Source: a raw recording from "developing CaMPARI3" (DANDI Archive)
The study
CaMPARI is a fluorescent calcium sensor that violet light converts permanently from green to red while calcium is high. It also dims reversibly on binding calcium, the opposite sign to GCaMP. To develop CaMPARI3, the authors compared CaMPARI1 and candidate variants in mice.

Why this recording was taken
It is one of many made to compare variants by two-photon imaging of living visual cortex. This is CaMPARI1 variant 8 in mouse phpV8-4 (listed age P60), delivered by retro-orbital PHP.N virus, excited at 950 nm, about 140 µm deep by the recording's name. It was made during visual stimulation; type and timing are not stored. Left: fluorescence; active neurons should darken. Right: same area, with the fall below each pixel's 85th percentile in noise units shown as white, so a calcium rise should light up. 150 frames, 0–59.6 s, 12 raw frames averaged each (about 0.4 s), smoothed in time and space. It is a 172x172 px crop of a 512x512 field, enlarged 2-fold; crop and excerpt were chosen using the authors' traces, so not a random sample. Scale unknown; orientation may be rotated or mirrored. Motion and bleaching are uncorrected; faint flickering mottle is noise, and movement, bleaching, stray light or vessel shadows may show.

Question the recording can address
Does the sensor's fluorescence change locally during the recording, and if so where and when?

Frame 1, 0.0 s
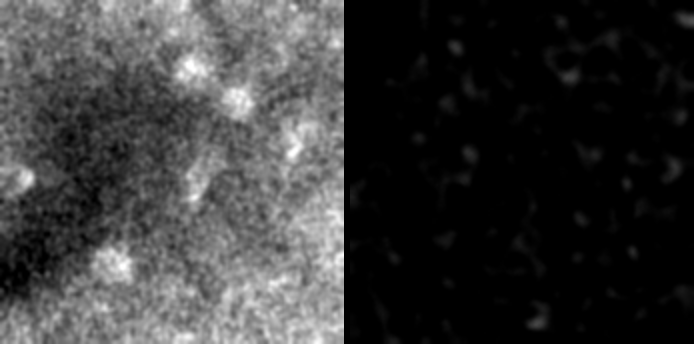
Neurons in the superficial visual cortex of a living mouse, probably layer 2/3 given the depth, are expressing a CaMPARI1 variant after viral delivery. Their somata sit in a felt of dendrites and axons, the neuropil. When visual input drives a neuron to spike, voltage-gated channels admit calcium. Calcium-bound calmodulin in the sensor then grips its partner peptide, and the linked fluorophore dims until calcium is pumped out again. A brief local darkening would therefore report firing; permanent conversion also needs violet light, and none is described here. The experiment asks whether this variant dims enough to reveal activity evoked in single cells.

At the start, about half a dozen somata are bright above diffusely labelled neuropil, so the sensor is expressed and mostly in its calcium-poor, bright form. Brightness alone cannot rank their activity, because expression also differs between cells. Some profiles are rounded and others irregular or crescent-like, perhaps because the optical plane cuts them differently or sensor is sparser in the nucleus. A broad dark zone running among them is probably the shadow of an overlying vessel, not a group of active neurons. The dimming map holds only weak, scattered specks, none convincingly filling a soma, so no calcium response is evident yet.

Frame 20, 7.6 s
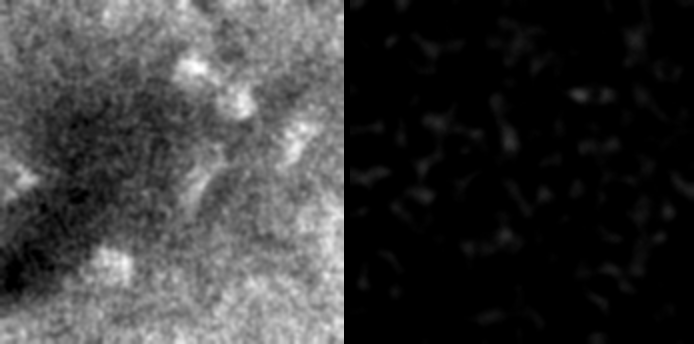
No labelled neuron shows a convincing calcium response over these 7.6 s, but the adjacent pair of somata gives a first candidate. From about 3 to 4.5 s both cells lose about 5% of their brightness, while the surrounding neuropil loses about 1%. The upper soma dims over much of its body and has partly recovered by 5.6 s. The lower one stays slightly dim to the end of the interval. The other somata dip less, or not at that moment.

Calcium entering with a few spikes in each neuron, binding sensor throughout the cytoplasm, could produce such a shallow whole-cell dip. The fall is only just larger than chance fluctuations in patches of neuropil of the same size, so it remains a candidate. Sideways movement is a poor explanation, because the tissue holds its position to a small fraction of a cell width. A small shift in depth, or blood passing above the pair, could still dim two neighbours together. The apparent changes of outline in these and other cells are no larger than the grain. Silence cannot be inferred elsewhere: stimulus timing is unknown, and sparse spiking could escape detection.

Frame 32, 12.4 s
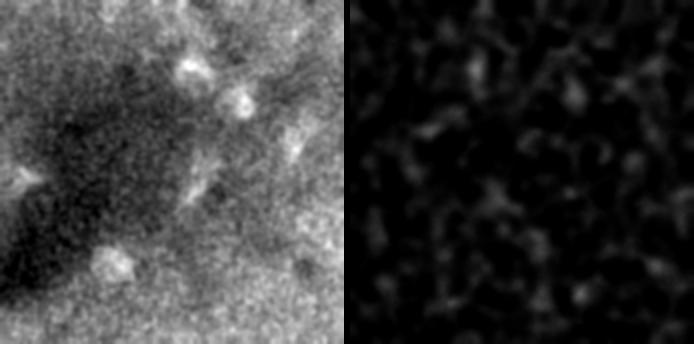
No labelled neuron shows a clear calcium response here. Instead the whole tissue dims gradually, with neuropil brightness falling about 2% between 8 and 12.4 s. The dimming looks patchy and reorganises within about a second, as noise does on top of a small shared fall, and it also affects the presumed vessel shadow.

Because shadow and neuropil fall roughly in proportion to their brightness, a shared loss of light fits well. In mouse visual cortex, neurons labelled with calcium-insensitive GFP also dim when blood volume changes above them (PMC12119086), so a vascular cause is possible. Coordinated calcium entry in many axons and dendrites cannot be excluded, and neither can slow bleaching from this stretch alone.

The paired somata keep the profiles they had in the first seconds: the upper cell is a bright arc above a dimmer interior, and the lower is more evenly filled. A small round dark area in the neuropil below the cells opposite the shadow has also been there from the start. It is probably an unlabelled soma or a small vessel cut across, seen by the absence of sensor.

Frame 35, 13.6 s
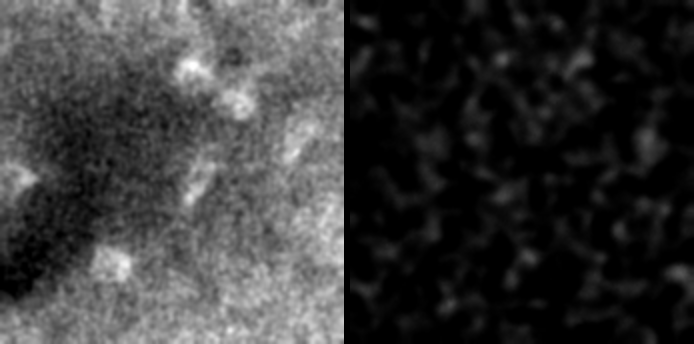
One labelled soma, across the neuropil from the vessel shadow, becomes a candidate for a weak calcium response. From 12.4 s it dims more than its surroundings, and by 13.2–13.6 s it is about 3% below its level at 12 s, much of it over the cell body. The neuropil meanwhile reaches a low near 12.8 s and is already recovering, so a shared loss of light does not explain the whole dip. The other labelled somata show no comparable extra fall.

Calcium admitted by a few spikes and binding sensor in the cytoplasm could do this. The evidence is modest: the extra fall is close to the largest chance fluctuations seen in similar areas of neuropil. The field does not move sideways appreciably and no cell changes outline beyond the grain, so movement is not a better-supported explanation, although a small local shift in depth remains possible.

The dark spots in the neuropil, including one beside the pair, are stationary gaps in sensor, probably unlabelled somata or vessels, whose visibility varies with the noise.

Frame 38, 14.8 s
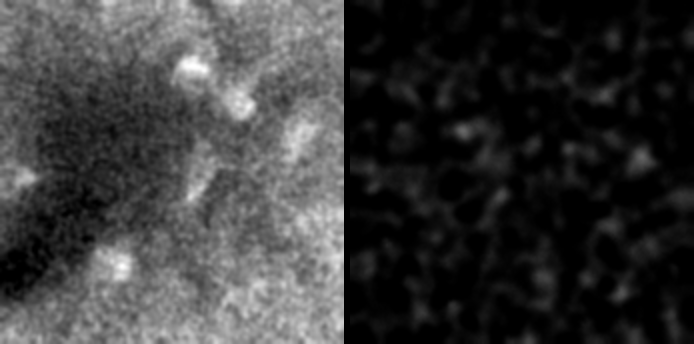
The candidate neuron brightens again, completing a shallow dip of about two to three seconds. Its extra dimming is clearly less at 14.0–14.4 s and is indistinguishable from the tissue level by 14.8 s. If spikes caused the dip, pumps and buffers are now clearing calcium and the sensor is releasing it. Reversal in place fits that reading and rules out bleaching, but the dip is only a little larger than chance fluctuations, so it stays a possible response.

A weak patch seen at the cell's lower end is probably noise, because calcium would not stay confined to one end of so small a soma for this long. An equally strong patch appears inside the vessel shadow, away from any labelled soma, which shows how little such spots exceed noise. The tissue as a whole remains slightly dim.

The other neurons keep their outlines once the grain is averaged out: the upper cell of the pair is a bright cap, and the elongated cell beside the shadow is a narrow split wedge. There is no sign that the tissue is moving through the focal plane.

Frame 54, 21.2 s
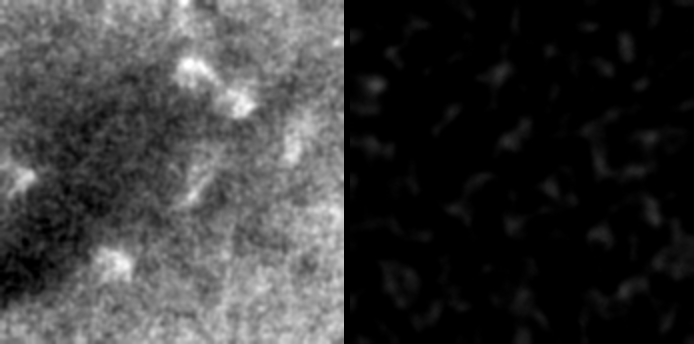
No labelled neuron shows a convincing calcium response between 14.8 and 21.2 s. The weak dimming shared by neuropil and vessel shadow subsides, reaches its least for this interval near 20.0 s, and returns only as faint specks by 21.2 s. This recovery counts against slow bleaching as the main cause of the earlier fall, because bleached sensor would not regain its brightness. Falling neuropil calcium could free the sensor, but recovery inside the shadow as well fits a shared change in light, for example in blood volume above the plane.

The rounded soma bordering the shadow makes a small, brief dip, about 3% around 18.4–18.8 s, and is back by 20 s while the neuropil stays steady. A few spikes could cause it, but it is close to the size of chance fluctuations. The lower cell of the pair brightens toward 20 s, so any calcium remaining in it has probably fallen. The other somata stay bright, with most of their sensor probably calcium-poor, and keep steady profiles.

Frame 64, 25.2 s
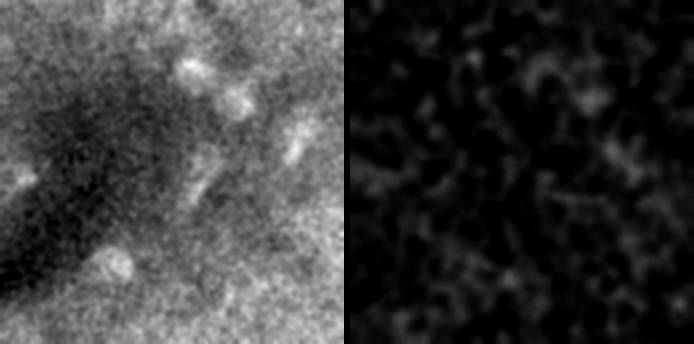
The tissue changes abruptly at the end of this interval. Until 24.4 s the neurons keep most of their sensor bright, with dimming near its lowest so far. Brightness then falls from 24.8 s, and by 25.2 s weak dimming has spread across neuropil and cell bodies. It is strongest in both somata of the adjacent pair, with the lower cell deepest, and in the two somata bordering the vessel shadow. The earlier candidate neuron falls no more than its surroundings.

A visual stimulus could do this by driving several neurons, with many axons and dendrites, so that calcium loads sensor in all of them. However, the vessel shadow dims too, roughly in proportion to its brightness, so a shared loss of light contributes. Visual stimulation can itself dim calcium-insensitive GFP in mouse visual cortex through blood-vessel changes (PMC12119086). Bleaching would not begin so suddenly. What a uniform loss cannot explain is that four somata fall further than the neuropil around them. One time point cannot say whether this is calcium or a slight shift in depth; dimming that outlasts the shared fall in particular somata would favour calcium.

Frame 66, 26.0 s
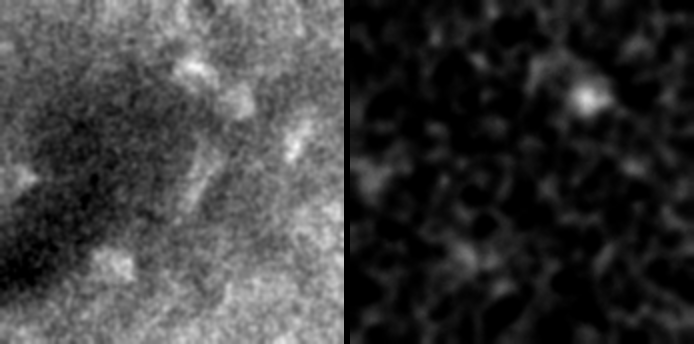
The lower neuron of the adjacent pair now gives the first convincing sign of a somatic calcium rise. Its dimming deepens at 25.6 s and again at 26.0 s, when it fills the cell body and clearly exceeds the background mottle. The soma has lost about 7–8% of its brightness since 24.4 s, against about 2% in the neuropil, and it keeps its position and outline, as expected if calcium binds sensor throughout the cytoplasm. Probably a burst of spikes, perhaps visually driven, is admitting calcium faster than pumps remove it, though temporal smoothing may stretch the rise.

It is not alone. The upper cell and the two somata bordering the shadow also dim by about 5–6%, more than the neuropil, so they may be responding weakly at the same time. The earlier candidate neuron and the elongated cell fall little more than their surroundings, so a uniform light loss cannot explain the pattern. A slight shift in depth could still contribute to the dip shared by the four somata, but the deeper fall in the lower cell is its own. Recovery in place, at a different pace from its neighbours, would strengthen the calcium reading.

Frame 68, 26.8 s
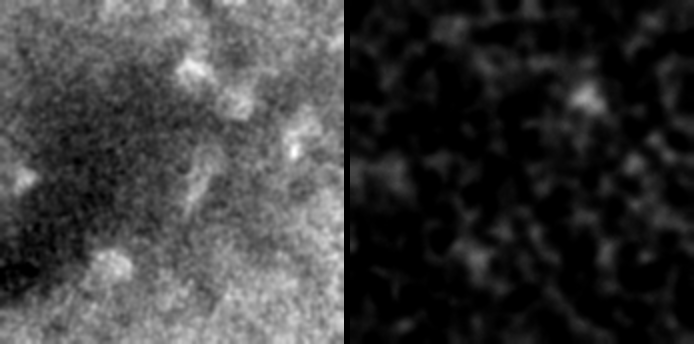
The lower neuron of the pair is past the peak of its response and starting to recover. Its dimming is still strong at 26.4 s and begins to weaken by 26.8 s, though it remains the clearest in the field. Calcium is probably being pumped out or buffered faster than it now enters, so some sensor is releasing calcium and brightening. The fall took a little over a second, from about 24.8 to 26.0 s, and the return is slower. That suits a brief burst of spikes, although smoothing and the slow calcium release known for CaMPARI1 (PMC6202339) could both stretch the tail.

The pair now separates. The upper cell and the cell at the shadow's far edge recover together with the neuropil over these 0.8 s, while the lower cell's extra dimming barely changes. This difference in pace makes a shared loss of light or a common shift in depth a poor account of the lower cell's episode. The rounded soma bordering the shadow also stays dim beyond the tissue level, so it may carry a weaker response of its own. No cell changes outline beyond the grain.

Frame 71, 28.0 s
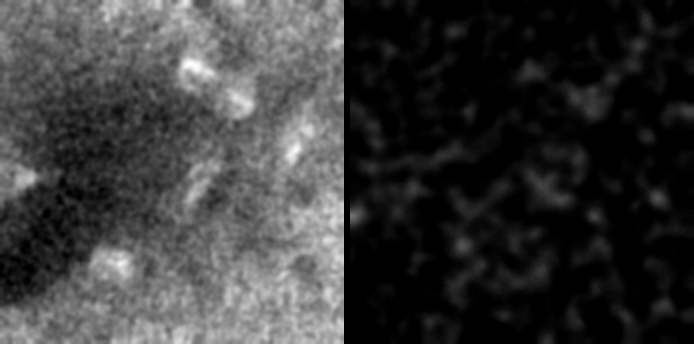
The lower neuron of the pair nearly completes its recovery, which strengthens the case for a transient somatic calcium rise. Its dimming falls step by step from 26.8 s until about half remains at 28.0 s, and only faintly in the dimming map, while the soma brightens in the same place and on both sides. Pumps and buffers are probably clearing calcium, so the sensor unbinds and regains fluorescence; bleaching would not reverse. Its extra dimming stays above half its maximum for nearly 3 s, with a decline slower than its rise. Sensor unbinding and smoothing may lengthen that tail.

The rounded soma bordering the vessel shadow becomes the second-best candidate in the field. It is still about 4% below its level before the episode at 27.2–27.6 s, when the neuropil has regained about half of its loss, and it brightens again by 28.0 s. The dimming is deeper on the side away from the shadow but reaches both halves. A small calcium rise is possible, though it exceeds chance fluctuations only modestly. A weaker dip in the elongated cell at 28.0 s is less certain still.

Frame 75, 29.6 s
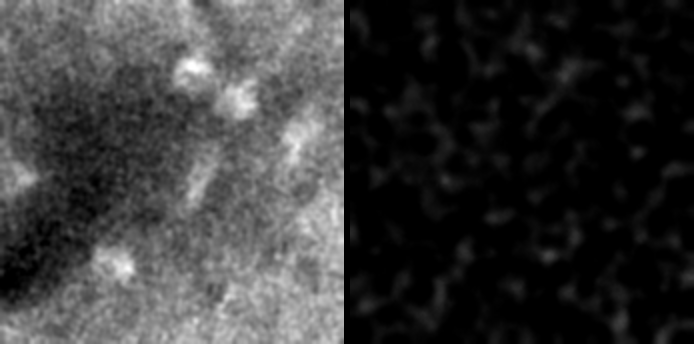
The lower neuron of the pair returns to rest. The dimming still present over its soma at 28.0 s halves by 28.4 s and is no longer distinguishable from the surrounding level by 28.8 s, and the cell body is fully bright from 29.2 s. Pumps and exchangers have probably brought calcium back near baseline, leaving most of its sensor calcium-free, and no second response follows here. Recovery over the whole soma, in place, supports the calcium reading.

Weak dimming across the neuropil and vessel shadow eases only slightly meanwhile, so a shared change in light overlapped the episode and makes the sensor's true decay hard to time. The elongated cell beside the shadow makes a small dip of its own, lowest at 28.0–28.4 s and gone by 29.2 s. A few spikes could cause it, but it is about the size of the largest chance fluctuations. The rounded soma bordering the shadow also regains most of its brightness by 29.6 s. A faint strip between the paired cells follows no cell body and is probably noise.

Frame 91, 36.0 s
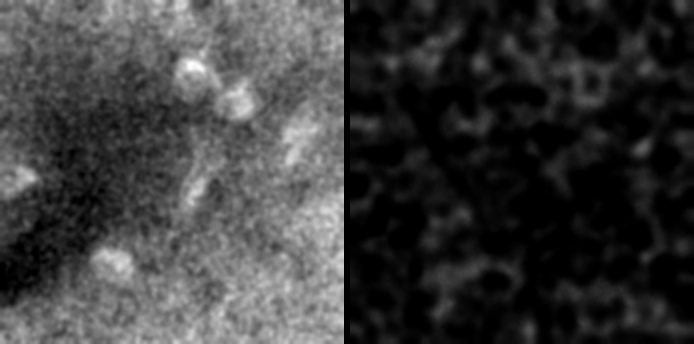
The upper neuron of the pair and the rounded soma bordering the shadow begin to dim together at the end of this interval. Before that the tissue reaches its brightest state near 32.4 s, with dimming at its minimum, so calcium in the labelled cells was probably near rest. The neuropil then loses about 2% by 34.0 s, holds roughly level to 34.8 s, and falls again toward 36.0 s.

Between 35.2 and 36.0 s the upper cell and the rounded soma darken faster than the neuropil around them, each losing roughly 3–4%. Calcium entering both cells during spiking could do this, and a slight shift in depth could too. The lower cell, the clear responder at 26.0 s, dims less. A loop of weak dimming crosses its upper border, but the soma is not filled as it was then. The vessel shadow dims as well, so part of the change is a shared loss of light. The elongated cell makes a small dip near 35.2 s that is already over; it is close to chance size.

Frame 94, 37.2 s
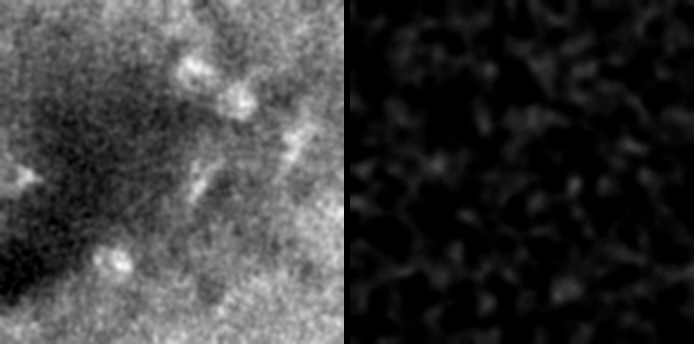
The upper neuron of the pair and the rounded soma bordering the shadow reach the low point of a shared dip at 36.4–36.8 s and then recover. At the low point the upper cell is at its dimmest so far, and the dimming covers most of both cell bodies. They fall about 5% from their levels at 34.8 s, against about 1% in the neuropil. By 37.2 s both have regained most of their brightness in place. Brief spiking in both cells, followed by calcium clearance, would fit. So would a slight, short shift in depth or a local change in blood, since cells and tissue dip together and the whole event lasts little more than a second. It is a candidate, weaker than the lower cell's episode at 26.0 s.

The lower cell contributes little: the loop at its upper border breaks up at 36.8 s, and its soma falls hardly more than the tissue, so a second response does not develop there. Dimming also subsides across neuropil and shadow, as a shared recovery of light would produce. The dark round spot in the neuropil is a fixed gap in sensor, probably an unlabelled soma or small vessel.

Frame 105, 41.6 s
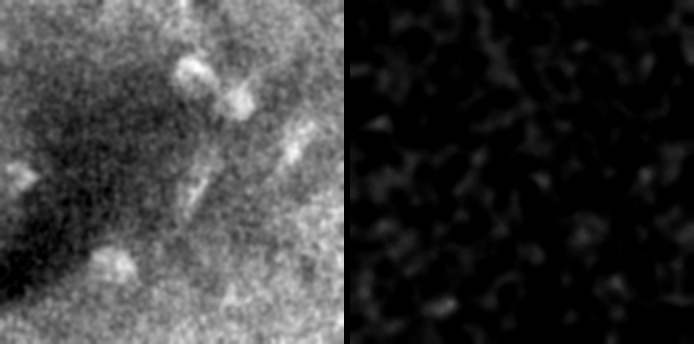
The labelled neurons stay near rest, with no convincing new calcium response over these 4.4 s. Most somata keep a steady brightness, so most of their sensor is probably calcium-free, and the widespread dimming of 36.0 s does not return. Neuropil brightness is nearly flat, a little below its peak near 32 s.

The nearest candidate is again the lower neuron of the pair. At 38.8 and 39.2 s a weak dim spot sits near the middle of its soma, then fades by 40.0 s. A few spikes could admit enough calcium for a faint dip, but the soma as a whole falls no more than the tissue, and the spot is no stronger than specks elsewhere, so noise is the simplest explanation. This is unlike 26.0 s, when dimming filled the cell body.

The cells keep their outlines and the dark round spot in the neuropil keeps its place, so nothing suggests that the tissue moved through the focal plane.

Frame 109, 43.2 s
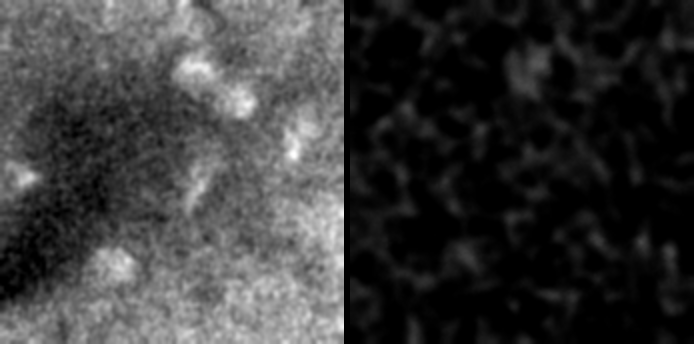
The upper neuron of the adjacent pair shows a patch of dimming, but it is not a convincing calcium response. From 42.4 s dimming appears on its side facing the vessel shadow, and by 43.2 s it is the clearest patch in the field. That side loses brightness while the side nearest its partner hardly changes, and the dimming spills into adjacent neuropil. Calcium entering a soma should spread through the whole cytoplasm within one time point. Averaged over the cell, the fall is little more than the tissue's, so chance fluctuation explains it well. Calcium in nearby dendrites or axons is possible.

The rounded soma bordering the shadow, meanwhile, begins to dim more evenly. It is about 2% down by 43.2 s and falling a little faster than the neuropil, which also starts a shared decline, shadow included. A small calcium rise in that cell, or a change in light or depth, could start this way. The lower neuron stays bright and other cells keep their outlines.

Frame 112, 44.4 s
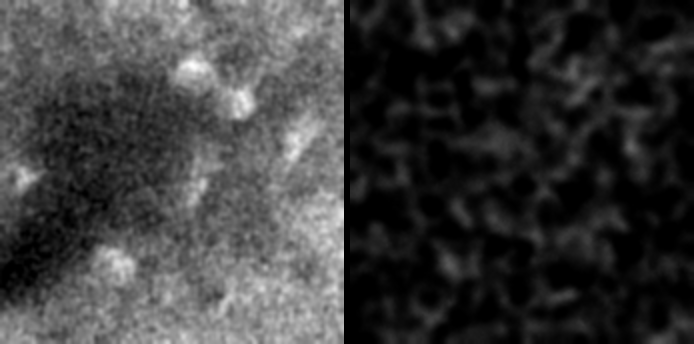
The rounded soma bordering the shadow becomes the main candidate in the field. It falls about 1% further by 43.6 s, to roughly 5% below its brightness at 35 s, and stays there through 44.4 s. Both halves of the cell dim about equally, as calcium spread through the cytoplasm would produce. Sustained weak spiking could hold calcium slightly raised. The excess over the neuropil is only about as large as the biggest chance fluctuations, however, and the neuropil and vessel shadow are sinking at the same time, so a shared change in light or depth accounts for part of it.

The upper neuron of the pair loses its one-sided patch by 44.0 s. The patch leaves as quickly as it came, unlike the slow recovery of its partner after 26.0 s, which suits noise better than calcium clearance.

By 44.4 s weak dimming spreads through neuropil and shadow alike. Strips along the borders of the lower paired neuron and the earlier candidate do not fill either soma.

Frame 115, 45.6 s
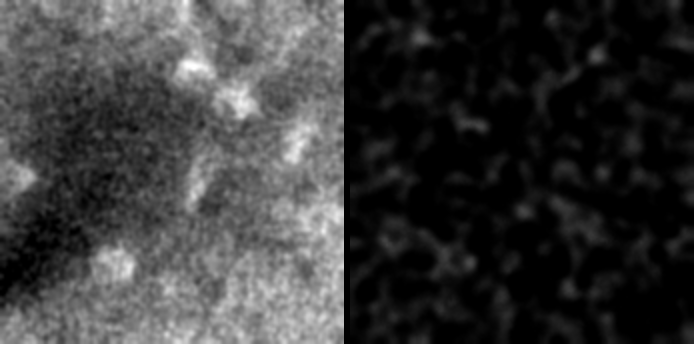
The tissue begins to settle back toward rest. Weak dimming across neuropil and vessel shadow is greatest near 44.8 s and then thins to scattered specks by 45.6 s. Calcium clearing from axons and dendrites could contribute, but recovery inside the shadow too favours a shared change in light.

The rounded soma bordering the shadow remains the only lingering candidate. It stays dim over both halves through 45.2 s, about two seconds in all, and starts to brighten at 45.6 s, later than its surroundings. A small, prolonged calcium rise would fit that lag, with pumps now gaining on entry. The excess dimming is only modestly above noise, so it remains a possibility.

Both cells of the adjacent pair are close to the tissue level and regaining brightness, so most of their sensor is probably calcium-free. Cell outlines are unchanged once the grain is averaged out.

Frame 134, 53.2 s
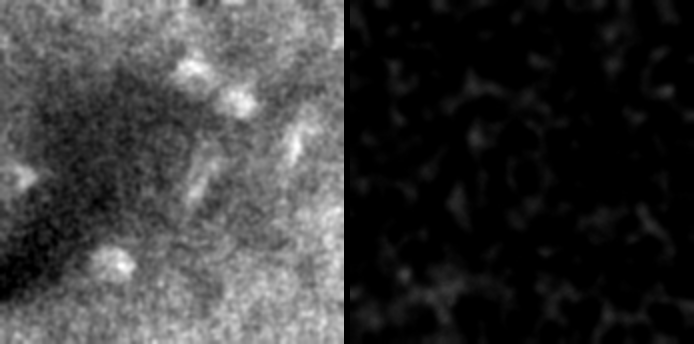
The labelled neurons remain near rest, and none shows a convincing calcium response over these 7.6 s. The scattered dimming of 45.6 s has largely gone by 46.8 s and is close to its minimum at 48.0 s, in neuropil and vessel shadow alike. Both cells of the adjacent pair stay bright, and the lower one is at its brightest around 51 s, so most of its sensor is probably calcium-free, although sparse spikes could be missed. Sensor that returns to near-maximal brightness this late also argues against substantial cumulative bleaching.

The rounded soma bordering the shadow, the last lingering candidate, is back to its earlier brightness by about 46.4–46.8 s and develops no sustained dimming afterwards. That reversal, in place, shows its earlier dip was not bleaching. The elongated neuron keeps its narrow, split outline throughout.

By 53.2 s faint dimming gathers in the neuropil beneath the rounded soma. Calcium in local axons and dendrites could cause it, but it is patchy and barely above noise.

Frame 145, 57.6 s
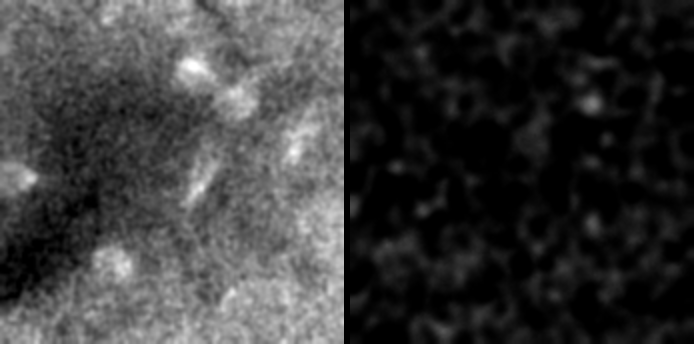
The lower neuron of the adjacent pair, the cell that responded at 26.0 s, may be starting a second, weaker calcium rise. It stays bright through 56.0 s, dulls from 56.8 s, and by 57.6 s has lost about 5% of its brightness, against about 2% in the neuropil. The field's clearest dimming is a compact spot over the bright middle of the soma, while its rim changes much less. Its partner stays close to the tissue level, so a uniform loss of light cannot explain it. A few spikes could admit enough calcium to dim some sensor, most visibly where the cell is brightest. The dimming does not fill the soma as it did at 26.0 s.

Dimming spreads through neuropil and shadow from 56.8 s, so part of the fall is shared. The rounded soma bordering the shadow also dulls by about 4–5%, and may join in weakly. No cell changes outline beyond the grain, and the thin dark line near the pair, probably a capillary, is a fixed feature. The neuropil dimming beneath the rounded soma at 53.2 s was gone by 54.0 s, so it was probably noise.

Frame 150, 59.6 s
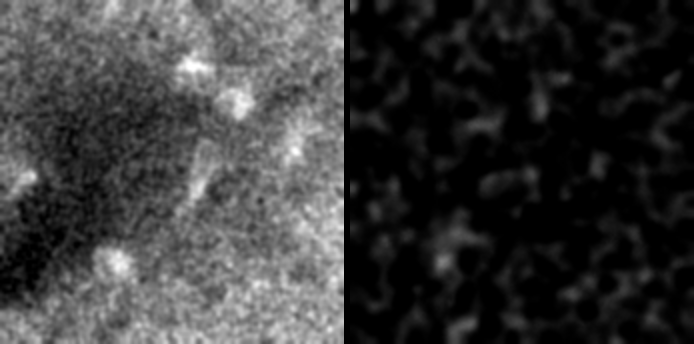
The lower neuron of the adjacent pair recovers from its weak second dimming, which supports, without proving, a small calcium rise. The dip holds through 58.4 s, begins to lift at 58.8 s and is gone by 59.2–59.6 s, while the cell body brightens in place. Neuropil and vessel shadow stay dim meanwhile, so this recovery belongs to the cell and is not a shared return of light. Pumps may be clearing calcium from a few spikes, but the dimming never filled the soma as at 26.0 s, and its size is only about three times the noise.

By 59.6 s the clearest dimming lies on the shadow-facing edge of the rounded soma and in adjacent tissue. Its core stays bright, so a somatic response is unlikely; grain is also coarser in this last frame, probably because temporal smoothing has fewer frames to use.

Over the recording, only the lower neuron's episode from about 24.8 to 28.8 s is a convincing local sensor response, and without stimulus timing it cannot be called visually evoked.

